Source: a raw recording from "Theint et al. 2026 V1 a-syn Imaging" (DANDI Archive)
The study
Lewy body dementias involve alpha-synuclein aggregates in cortical neurons and impaired visual perception. Thy1-jRGECO1a mice were injected in primary visual cortex (V1) with alpha-synuclein pre-formed fibrils, which seed aggregates, or a control solution, then imaged awake through a cranial window over months, with a black screen or drifting gratings.

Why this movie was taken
To sample activity during visual stimulation 1 month after injection. Awake, head-fixed mouse 432, upper layers of V1; fibrils or control is not stated. Two-photon imaging of jRGECO1a, a red calcium indicator that brightens in neurons and their processes when they fire; it does not report aggregates. Left: fluorescence, fixed contrast. Right: same field, dF/F above each pixel's 30th percentile in this clip, black 0% to white +99%, smoothed, dim pixels damped; faint flickering grain is photon noise. By protocol, gratings in one of 8 directions were shown to the opposite eye for 1 s with 3 s gray between; onsets and directions are not in the file. Excerpt of 59.6 s, 150 frames, 0.4 s apart (4 raw frames at 10 Hz averaged), so fast events are blurred. Rigidly aligned; depth motion and bleaching uncorrected. Pixels 1.1 µm.

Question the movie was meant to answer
Which neurons in the field change fluorescence during grating presentation, when, how strongly, and how much together?

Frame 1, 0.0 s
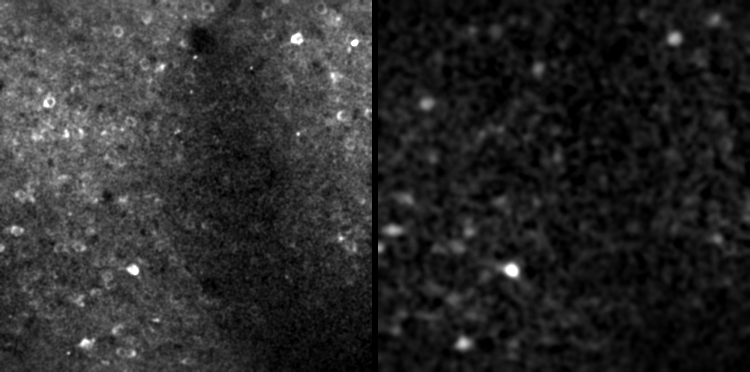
These are excitatory neurons of upper-layer mouse V1, probably mostly layer 2/3 pyramidal cells, given the Thy1 promoter and the depth. Many somata appear as rings because jRGECO1a fills the cytoplasm and largely spares the nucleus; the haze between them is mainly dendrites and axons. When a cell spikes, calcium enters through voltage-gated channels, binds the sensor and raises fluorescence, which then decays over several hundred milliseconds, so each 0.4 s frame merges the spikes of a burst. In healthy V1, each neuron prefers certain grating orientations or directions, so a stimulus recruits a sparse subset, and locomotion and arousal adjust the gain. Seeded alpha-synuclein could disturb this responsiveness or coordination, but this animal's treatment is unknown and aggregates are invisible here.

At the start, activity is sparse. One neuron in the lower left is strongly active, its soma at the top of the dF/F scale with a faint extension that may be a proximal dendrite. A handful of others, including cells at the left edge and one at the upper right, are moderately above their own baselines, while most are quiet. Whether a grating is on cannot be told. The dark central band is probably a shadow from an overlying vessel, so silence there is weak evidence of inactivity.

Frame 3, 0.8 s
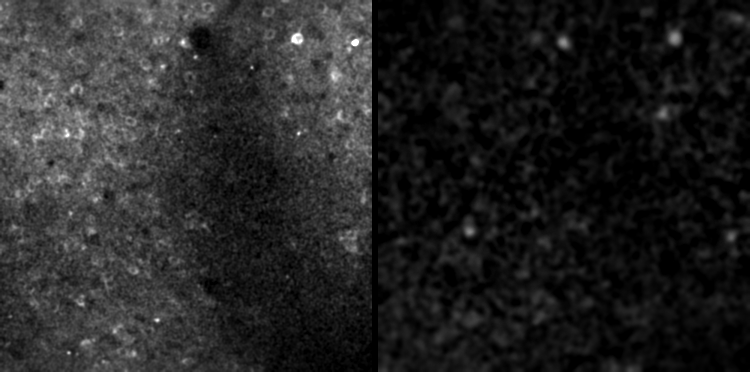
The opening activity is subsiding while a few other neurons take over. The strongly active lower-left neuron drops to a moderate signal by 0.4 s and to near baseline by 0.8 s, so its burst had probably ended by the first frame or soon after. Its fading would then reflect calcium extrusion and release from jRGECO1a. The moderately active left-edge cells fade too, faster in dF/F than the lower-left cell, and the diffuse signal of dendrites and axons declines with them.

The upper-right neuron weakens at 0.4 s and brightens again at 0.8 s, which suggests renewed firing. A cell beside the dark, vessel-like spot at the top becomes active at 0.8 s, while one near the right edge peaks at 0.4 s and is already dimmer. These staggered, scattered signals show no field-wide synchronous recruitment. The handover could be the end of a grating response or spontaneous activity. The fixed structure of the field holds steady through these frames, so the changing rings reflect calcium rather than a shift in depth.

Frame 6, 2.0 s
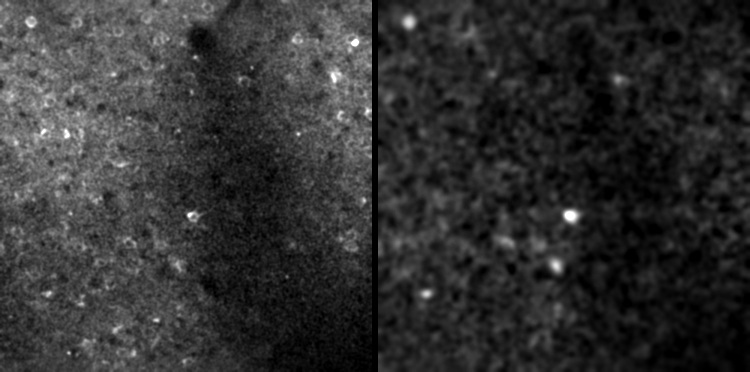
The network goes from a brief lull to a new, still sparse round of activity. By 1.2 s most of the earlier cells are near baseline. The bright upper-right neuron fades to a dim ring that is still visible at 2.0 s, which favours calcium clearance over loss from the focal plane.

At 1.6 s different neurons become active, including one near the right edge whose soma and short processes brighten, and two on the left side near the margin of the shadow. The right-edge cell is back near baseline in dF/F by 2.0 s, while one shadow-margin cell climbs to the top of the scale, suggesting continued or stronger firing. A neighbour below it, one at the lower left and one at the upper left are also bright by then.

The diffuse signal also rises at 1.6 s, by about 10% on the right and 16% on the left, and persists, as expected if many dendrites and axons receive a shared drive. A visual response or an arousal change could produce this. The tissue shows no sign of moving in depth.

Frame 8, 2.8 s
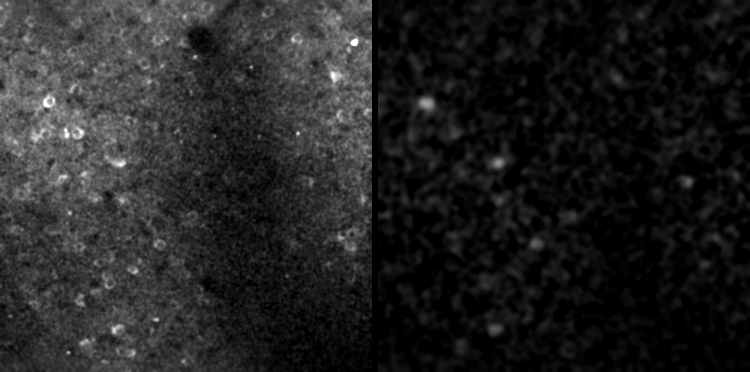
The round of activity that peaked around 2.0 s ends quickly, and a different, weaker set of cells brightens. By 2.4 s the shadow-margin neuron has dropped from the top of the dF/F scale to a moderate signal while its ring remains visible, which fits calcium clearance after a burst. Its lower neighbour and the upper-left cell also fade, and the lower-left cell reaches baseline.

At 2.8 s a few cells on the left and one on the right rise moderately. They are probably newly firing: the fixed structure of the field is unchanged between these frames, and the rings that have disappeared belong to cells that were bright only while active. The handover is therefore weak but usable evidence of sequential recruitment.

The diffuse signal collapses across the field, from well over 10% to about zero in 0.4 s. In other Thy1-jRGECO1a mice the sensor's signal halves in roughly 110–180 ms after a visual response (PMC6181368), so a shared drive that stops abruptly can account for nearly all of this fall without movement of the tissue.

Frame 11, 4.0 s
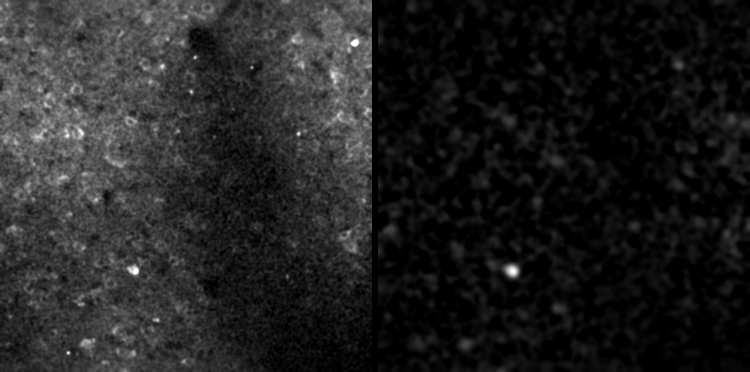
The network passes through another brief round of activity that narrows to one strongly active neuron. At 3.2 s two neighbouring left-side neurons reach the top of the dF/F scale, and several others rise moderately. The lower of the pair was already rising at 2.8 s, which supports real firing that built up over two frames. By 3.6 s the pair has faded sharply as a lower-left neuron, the one that was bursting at 0.0 s, brightens; it is brighter still at 4.0 s, when nearly all others are near baseline. Its calcium was probably sustained by continued spiking.

The rings around it keep their shape at 4.0 s, so the quiet there is a real drop in activity rather than a change of focus.

The diffuse signal rises by about 7–9% at 3.2–3.6 s, roughly half the size of the previous rise, and falls again. This comes about 1.6 s after that earlier rise, too soon for both to follow grating onsets 4 s apart, so an offset response, spontaneous activity or arousal probably contributes.

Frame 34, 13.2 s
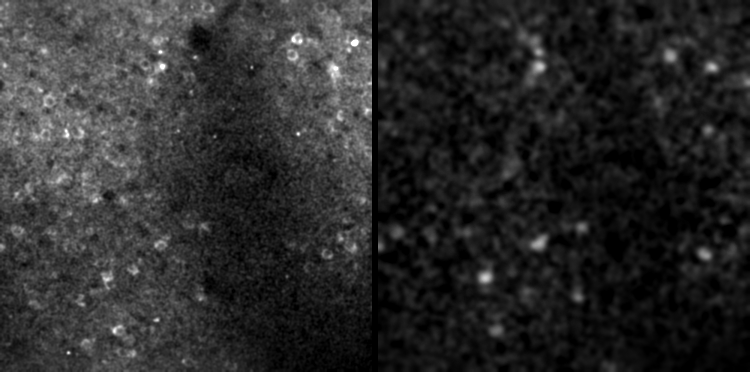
V1 now shows a rhythm: the diffuse signal crests at 4.4, 8.4 and 12.4 s, each crest 4.0 s after the last. That is the spacing of the gratings, so dendrites and axons across the field are probably being driven by each presentation. Between crests the neuropil falls to its floor, as at 6.4 s.

Individual neurons ride on this unevenly. At 4.4 s a neuron at the top right reaches the top of the dF/F scale. At 9.6 s a left-side neuron does so with a smaller diffuse rise between crests, and both have collapsed by 10.4 s. One upper-left neuron is raised from about 11.2 s while the neuropil is quiet, which points to its own firing.

At 12.4 s the neuron beside the vessel-like spot bursts, with cells at the right edge, the lower edge of the shadow and, by 12.8 s, the lower right. At 13.2 s the membership has changed and about ten neurons are moderately raised. This looks like shared recruitment by a stimulus. The lower-left neuron that dominated at 4.0 s is a dim ring, its calcium cleared.

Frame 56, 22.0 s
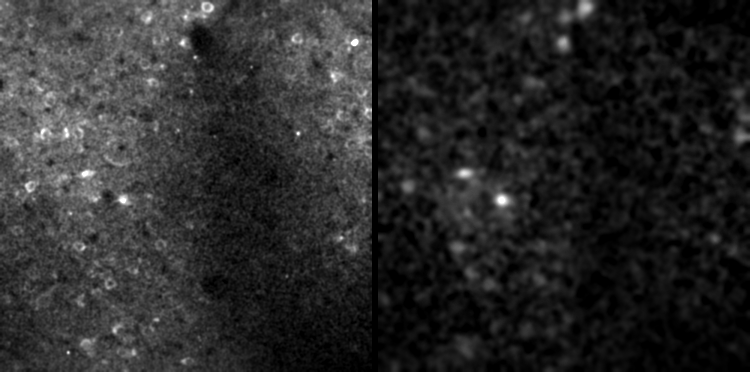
V1 continues to alternate between quiet moments and brief activity, still on the 4 s rhythm: after a near-silent trough at 14.0 s the diffuse signal is high from 16.4 s and again at 20.0–20.4 s. The neuropil thus keeps the grating schedule, while the active neurons change each time. The neurons raised at 13.2 s are mostly near baseline by 22.0 s.

Two lower-left neurons are already rising at 19.6 s and reach the top of the dF/F scale at 20.0 s, which fits bursts in a small subset. Both fall almost to baseline by 20.4 s, as expected for a sensor that halves in under 200 ms in these mice (PMC6181368). At 21.2 s, after the diffuse crest, two cells near the vessel-like spot burst. At 18.0 s several cells brighten in a row along one scan line, a pattern a momentary scanning disturbance explains better than firing.

At 22.0 s the neuron beside a small dark gap on the left and another above it brighten strongly, with faint local haze, perhaps their dendrites. Both were moderately raised earlier, at 19.2 and 18.4 s respectively, so they do not simply fire together.

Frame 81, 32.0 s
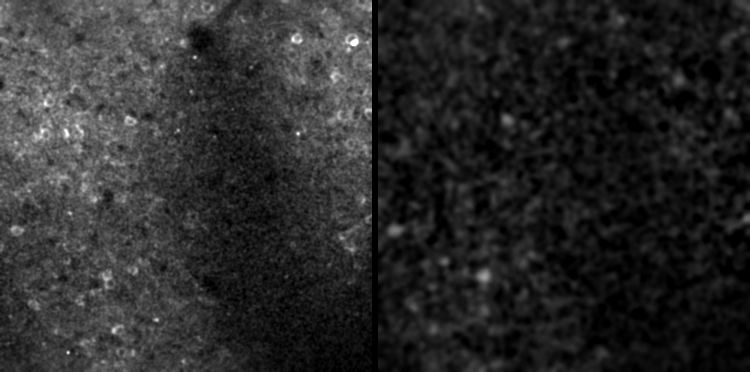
V1 goes through two more shared crests, falls almost silent, then begins to recruit again. The diffuse signal peaks at 24.4 and 28.4 s and climbs again at 32.0 s, so it continues on the 4 s grating schedule kept since 4.4 s.

The two neurons that were bright at 22.0 s are near baseline at 28.0 s. At 28.4 s the neuron beside the vessel-like spot, a shadow-margin neuron and a lower-right neuron brighten with the crest. The first two keep climbing to 29.2 s, while the diffuse signal is already falling, so they probably fire for most of the 1 s grating. The shadow-margin neuron has lost most of its signal by 29.6 s and is near baseline by 30.0 s, as its calcium clears. A right-edge neuron is at the top of the scale at 29.6 s, outside this group.

By 30.4 s the neuropil is at its quietest so far, yet the rings are unchanged, so the shared drive itself has lapsed during the gray interval. A left-edge neuron is raised from 31.2 s, and a lower-left neuron bursts at 31.6 s and is fading at 32.0 s.

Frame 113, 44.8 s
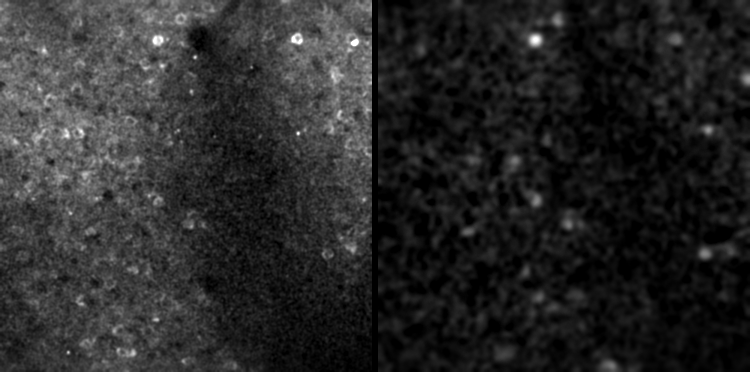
V1 keeps answering the 4 s schedule with field-wide crests at 36.4, 40.4 and 44.4 s, and between them small groups fire on their own. One upper-right neuron stands out: it reaches the top of the dF/F scale at 42.0 s and stays there at 42.4 s while the rest of the field is nearly silent, so strong firing of its own is more likely than shared drive. It weakens at 42.8 s, strengthens again by 44.0 s, suggesting a second burst, and is dimming by 44.8 s.

Around it, a lower-left neuron peaks at 40.8 s. At 41.6 s a neuron beside the dark gap and one above it brighten. They are not the pair active at 22.0 s: this one lies on the other side of the gap, and the upper one was active at 3.2 s. Two adjacent lower-left neurons are bright at 43.2 s and gone by 44.0 s.

At 44.4 s the neuron beside the vessel-like spot and cells at the right edge and lower right fire together. The same group fired at 12.4–12.8 s, eight gratings earlier, as expected if the eight directions repeat in a fixed order and these neurons are tuned.

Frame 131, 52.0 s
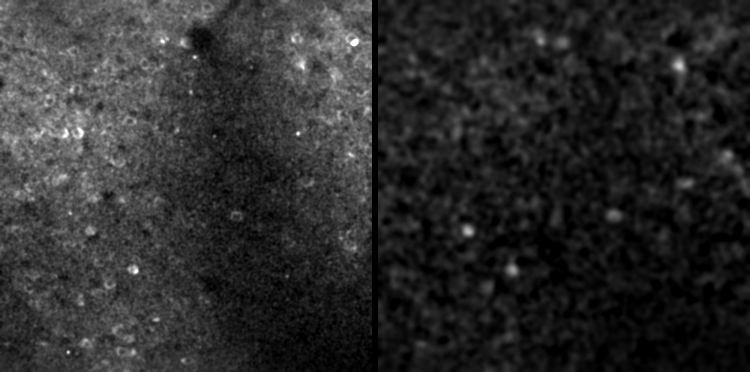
V1 falls almost completely silent, then recruits a scattered group of neurons. After a silent stretch from 46.4 to 47.6 s the diffuse signal crests at 48.4 s, and a lower-left neuron reaches the top of the dF/F scale, holds there at 48.8 s and is near baseline by 49.6 s. A shadow-margin neuron is briefly raised as the field quiets; by 50.4 s even the neuropil is at its lowest level yet. The rings remain visible and the fixed structure is unchanged, so the shared drive has lapsed rather than the tissue leaving focus.

At 50.8 s two left-side neurons and one on the right become strongly active ahead of the next crest, joined by two adjacent lower-left neurons by 51.2 s. One of these is the neuron that was bursting at 0.0 s. The left cells fade by 51.6 s while the lower-left pair stays bright, suggesting longer firing. By 52.0 s that pair is fading, and another left-side neuron, an upper-right neuron and a shadow-zone cell brighten.

The diffuse signal is high again by 52.0 s. With crests at 44.4 and 48.4 s, this continues the grating schedule; the burst at 50.8–51.2 s lies outside it and is probably spontaneous.

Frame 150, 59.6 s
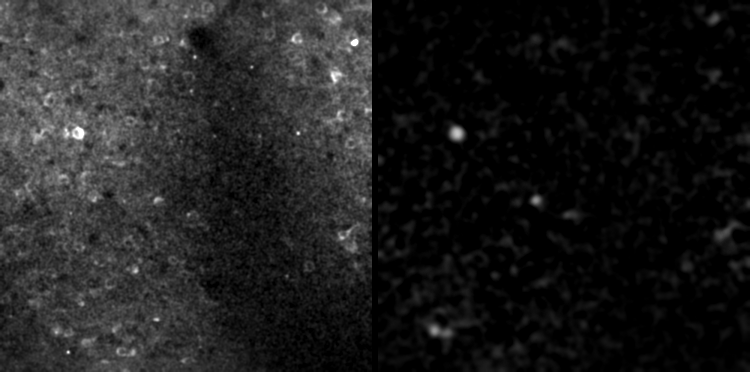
V1 ends the excerpt as it has run throughout: shared rises, near-silent troughs, and a few neurons firing largely on their own. The crest begun at 52.0 s lasts to 52.8 s. At 54.0–54.4 s two neighbouring upper-right neurons reach the top of the dF/F scale while the neuropil is low. At 55.6 s the diffuse signal is high and a left-side neuron, one near the dark gap and an upper-right neuron are bright. Most fade by 56.0 s, quickly but within what this fast sensor allows.

A second, smaller diffuse rise follows at 56.4 s, exactly on the 4 s schedule, so the one at 55.6 s came early and probably mixes in spontaneous or arousal-related drive. With it, another upper-right neuron and shadow-zone cells brighten, and so do the right-edge and lower-right cells that fired at 44.4 s.

At 58.0 s the first upper-right neuron is bright again against almost silent neuropil, suggesting another burst. By 58.4 s nearly everything is at baseline. A shadow-margin neuron rises at 59.2 s, and at 59.6 s one left-side neuron brightens strongly while its adjacent ring does not. The quiet neuropil at 59.6 s matches the late gray interval of earlier cycles.

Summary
Upper-layer V1 excitatory neurons fire sparsely on top of a rhythmic shared drive. Spikes admit calcium, jRGECO1a brightens, and the signal decays within a few hundred milliseconds as calcium is cleared. Dendrites and axons contribute a diffuse signal that reflects shared input.

Over 59.6 s the diffuse signal rose and fell every 4.0 s, by about 13% on average, cresting near 8.4, 12.4, 16.4 s and so on to 56.4 s. The early rise at 1.6–2.0 s lay off this schedule. Only a few neurons were strongly active at a time and their identity kept changing. One lower-left neuron was bursting at 0.0 s, again at 3.6–4.0 s, and strongly near 36.8 and 51.2 s. The neuron beside the vessel-like spot fired with the crests at 12.4, 16.4, 28.4 and 44.4 s, among others. Near-silent troughs fell between, for example at 14.0, 30.4, 50.4 and 58.0 s. Fixed structure stayed in focus, so depth motion explains little of this. Mean fluorescence fell about 3% from the first half to the second, possibly bleaching, with no trend in the number of strong events.

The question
The movie answers most of this. The 4 s rhythm, well above chance, is the grating schedule, and it is missing from the spatial activity pattern of this mouse and of another before a black screen. It scales with local tissue brightness and is weak inside the vessel-like spot, so it is not light leaking from the screen. Neuropil in mouse V1 is known to respond to gratings more reliably than single cells (PMC5519560).

When: most stimulus-linked signals crest 0.4–0.8 s into the cycle that starts at 0.0 s. Which: after subtracting the local diffuse signal, about 60 of 250 candidate active sites, not all certainly somata, keep a clear preference for one part of the cycle. How strongly: the best roughly double their fluorescence, some passing the +99% display limit, and tuned cells respond to only some presentations.

How much together: the diffuse signal moves as one, but strong bursts usually involve one to five neurons. The population pattern recurs 32.0 s later, after eight gratings. Neurons at the right edge, lower right and lower edge of the shadow fire together at 12.4–13.2, 24.4–25.2, 44.4–45.2 and 56.4–57.2 s. This is the signature of direction- or orientation-tuned neurons seeing eight directions in a repeating order. Which direction each prefers cannot be assigned, and treatment effects cannot be judged.

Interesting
1. Some neurons may respond to the end of the grating. A source above the lower-left neuron is raised near 1.6, 21.6, 25.6, 29.6 and 33.6 s, about 1.2 s after the main crest, where the diffuse signal also has a small secondary bump. That lag is close to the 1 s grating duration. Confidence is moderate; recorded onsets and longer gratings would separate an offset from a delayed response.

2. The lower-left neuron fires mainly late in the gray interval and around the inferred onset, with very unequal strength and many missed cycles, so it is not a simple grating response. Spontaneous drive, arousal or expectation of the regular stimulus could explain this; abnormal excitability is only a guess. I am confident of the timing, not its cause. Pupil size, running and irregular intervals would test it.

3. A small, very bright body beside an upper-right ring changes by only about 3%, and several small puncta also persist. The body is smaller than the neighbouring somata, so it may not be a filled neuron; nuclear filling was not seen in Thy1-jRGECO1a mice, whereas lysosomal accumulation was (PMC6181368, PMC4846379). Sensor in lysosomes or autofluorescence is more likely. Spectral imaging and histology for lysosomes and phosphorylated alpha-synuclein would tell.

